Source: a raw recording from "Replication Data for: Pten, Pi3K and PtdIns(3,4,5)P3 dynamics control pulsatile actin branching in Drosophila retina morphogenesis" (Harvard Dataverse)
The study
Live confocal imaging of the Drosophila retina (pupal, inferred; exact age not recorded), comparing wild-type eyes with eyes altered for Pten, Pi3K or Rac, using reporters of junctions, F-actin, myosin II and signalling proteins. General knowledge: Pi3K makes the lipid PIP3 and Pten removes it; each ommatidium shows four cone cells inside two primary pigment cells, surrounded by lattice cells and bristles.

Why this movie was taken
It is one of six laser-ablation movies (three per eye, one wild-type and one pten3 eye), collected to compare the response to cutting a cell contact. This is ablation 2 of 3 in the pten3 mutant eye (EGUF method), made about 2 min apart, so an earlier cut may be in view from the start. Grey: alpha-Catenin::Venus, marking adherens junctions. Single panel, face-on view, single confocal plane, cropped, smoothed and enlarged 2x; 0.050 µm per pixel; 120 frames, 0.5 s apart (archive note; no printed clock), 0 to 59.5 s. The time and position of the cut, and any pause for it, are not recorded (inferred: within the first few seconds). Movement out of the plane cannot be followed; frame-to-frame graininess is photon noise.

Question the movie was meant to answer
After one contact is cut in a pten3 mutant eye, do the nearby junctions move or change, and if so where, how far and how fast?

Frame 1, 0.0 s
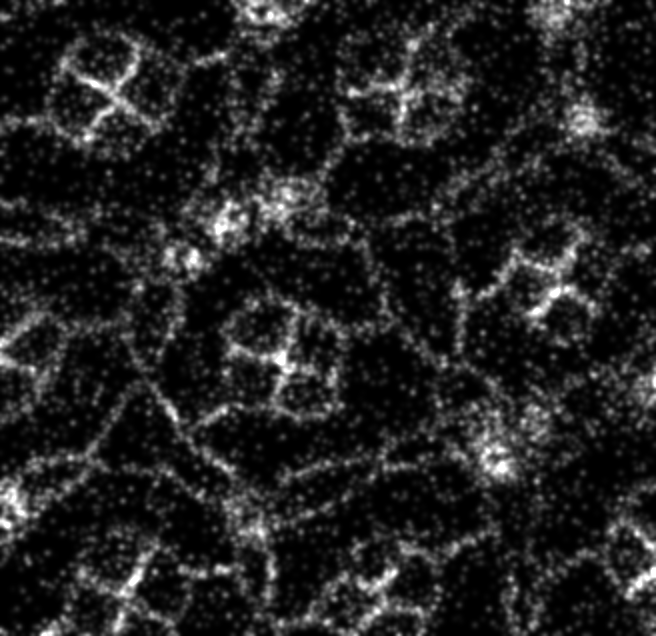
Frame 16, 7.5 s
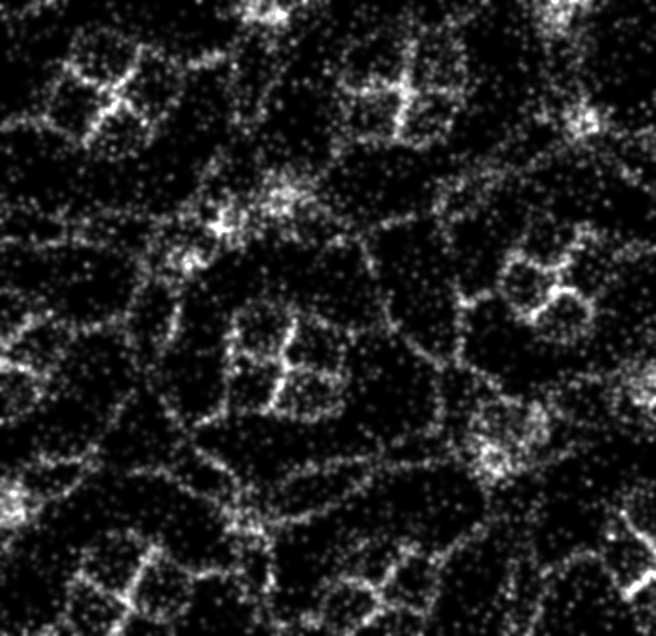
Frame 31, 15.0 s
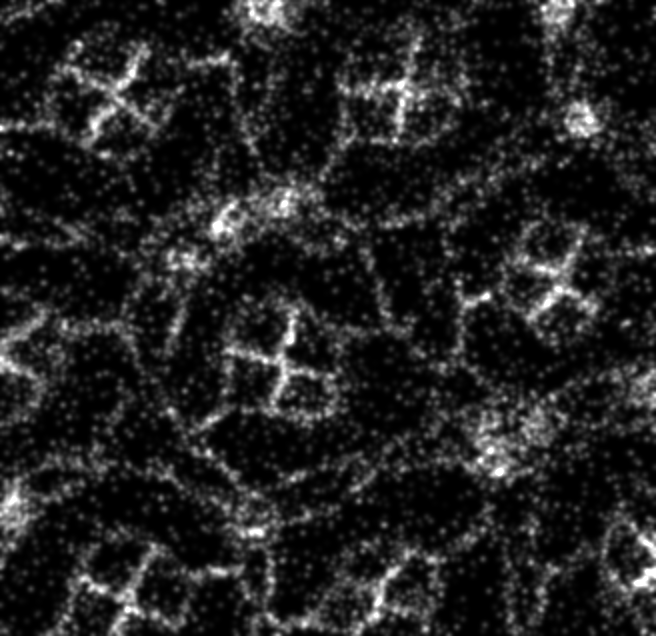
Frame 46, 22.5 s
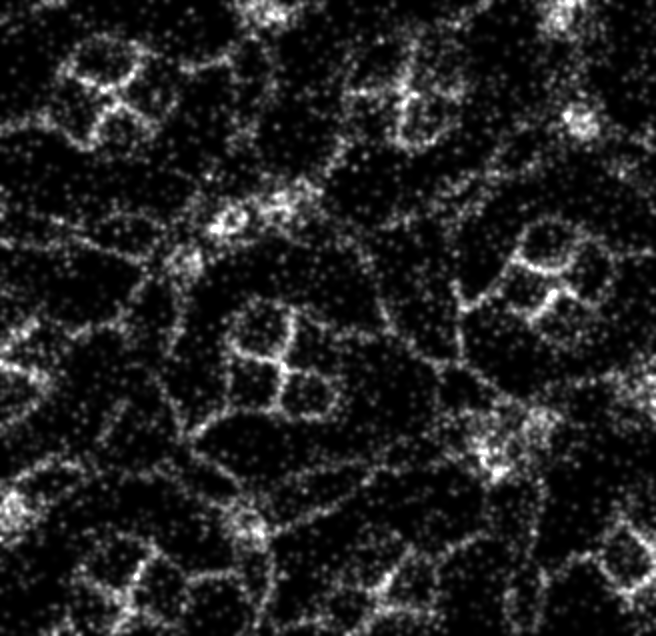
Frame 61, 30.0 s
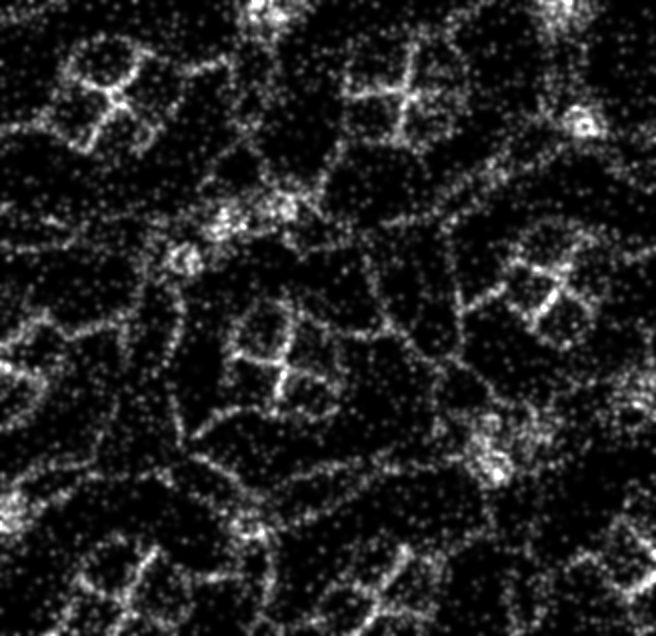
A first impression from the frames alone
The lattice contact loses a third of its α-Catenin signal but holds for about 11–12 s before it parts. Seen and measured in the notes: the signal drops abruptly at 2.5 s, strand spacing stays flat until about 14 s, then widens at about 0.06 µm/s. The other two cuts in this eye and one wild-type cut began opening within about 1 s. A purely viscous junction cut cleanly should recoil at once and fastest at the start. A delay followed by near-constant speed suggests a residual link (cortex, cadherin clusters or membrane) that failed under load, like creep failure. Alternatives are low initial load with later active pulling, or an unrecorded second laser exposure.

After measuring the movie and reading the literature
A laser-hit cell contact opens ten seconds late
In one of five laser-cut movies of the fly eye, in an eye lacking Pten, the narrow contact between two lattice cells kept an adhesion spot and stayed closed for about 9 to 14 seconds after the pulse before slowly opening, for a reason the movie cannot settle.

First, what could not be tested: there is no laser log, dose series, membrane, actin, myosin or calcium signal, and the source paper could not be read. The cause of the delay is therefore open. One test came out against the explanation I first preferred: the total adhesion signal lost within a wide disc is 26%, no less than in two of the three promptly opening cuts (20% and 20%; the third lost 46%). A merely weak pulse is not supported.

What is seen is solid. Two lattice cells in the pten3 eye meet at a pinch beside the central ommatidium. The pinch dims at frame 6, when the prompt cuts also lose signal. It stays closed, and strand spacing starts to widen at about 12.5 s above and 17 s below the pinch, 9-14 s after the hit. The right strand drifts out before the left. The same tracking finds prompt opening in 3 of 3 prompt cuts, and prompt recoil added to this movie's noise is recovered at 1.5-3.5 s in 30 of 30 trials. Of five hit contacts, three open at once, one opens late and one, in wild type, hardly opens.

Where the signal was lost differs. The core of the pinch loses about 20%, the flanking strands more; prompt cuts lose 76-94% at the core. Part of that contrast arises because strands that part leave the measuring box, so it is not independent evidence. A cut that spared the core, leaving a link that failed later, remains the leading account at about even odds. That the core bore load or crept is untested.

The main rival is low load followed by active pulling, including a delayed wound contraction. The opening speed is not exceptional: one of four uncut contacts briefly matched it, though its net change was only 0.22 µm, and no uncut track widened by more than 0.84 µm against 1.5 µm here. Cut 1 had already released the other side of this ommatidium, yet cut 3, also near an open cut, recoiled at once.

Could processing have made it? Single plane, 1-pixel smoothing and 2x enlargement blur space, not time, and frames are not duplicated; averaging over 3-5 frames shifts onsets by a second or so, not ten. A link above or below the plane cannot be seen, and the clip shows only 2.5 s before the hit.

The nearest paper opened is PMC6424563: in Xenopus a vertex moves only after adhesion between two cells fails. New here is one timed case in fly retina. It says nothing about Pten: the eye's other two cuts opened promptly.

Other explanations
1. Low load at the cut, then active pulling (a pulse, or a delayed wound-induced contraction): about 33%. For: total signal loss is as in prompt cuts; the peak opening speed is matched briefly by one of four uncut contacts; cut 1 had released the far side of the same ommatidium. Against: net widening of 1.5 µm exceeds every uncut track (at most 0.84); cut 3, also near an open cut, recoiled at once. No myosin or calcium marker.
2. Bleaching only, unrelated widening: about 10%. For: WT contact 3 dims and barely opens. Against: the gap persists in movie 3 at 3.7-3.9 µm.
3. Second pulse: about 3%. No matching signal step (z not below -2.9 around 16.5 s); a non-bleaching pulse remains possible.
4. Tracking, focus or processing artefact: about 2%. The tracker finds prompt recoil in 3 of 3 prompt cuts and in injected traces.
5. pten3 effect on adhesion: about 2%; the other 2 cuts in this eye open at once.

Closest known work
PMC6424563 (opened at passages), nearest: Xenopus embryo junction ablation; a vertex in jasplakinolide 'only begins to separate' after perpendicular forces cause loss of adhesion between the two cells. Same: movement after a cut waits on residual adhesion. Differs: drug-treated frog tissue with peeling stubs. Left as new: an untreated-by-drug retinal contact, with the wait timed at about 9-14 s, one case.
PMC10366990 (opened at passages): underpowered pulses bleach without rupture in Drosophila embryos; no late opening in the passages read.
PMC4775222 (opened at passages): edge retraction of 0.6-0.8 µm/s in Drosophila embryos; prompt recoil used as tension readout.
PMC11888364 (opened at passages): edge ablation in Drosophila embryos; no delayed parting in passages read.
PMC10933735 (abstract only): delayed failure of gels, not tissue.

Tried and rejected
A weaker pulse, my first explanation, is withdrawn: total loss matches two prompt cuts. My earlier claim that uncut contacts all move several times more slowly is withdrawn: one briefly reaches the same speed. One track in a check labelled uncut ('C2 uncut upper') probably lies in the wedge opened by cut 1 and is not counted. WT contact 3 is not clean support for weak cutting: its best core box falls only 96 to 73, although a box at the hit falls 69 to 33. Raw drop search was dominated by bristle flicker. Prompt exponential recoil fits worse. The site-2 contact looks like a closed X throughout movie 1, by eye only.

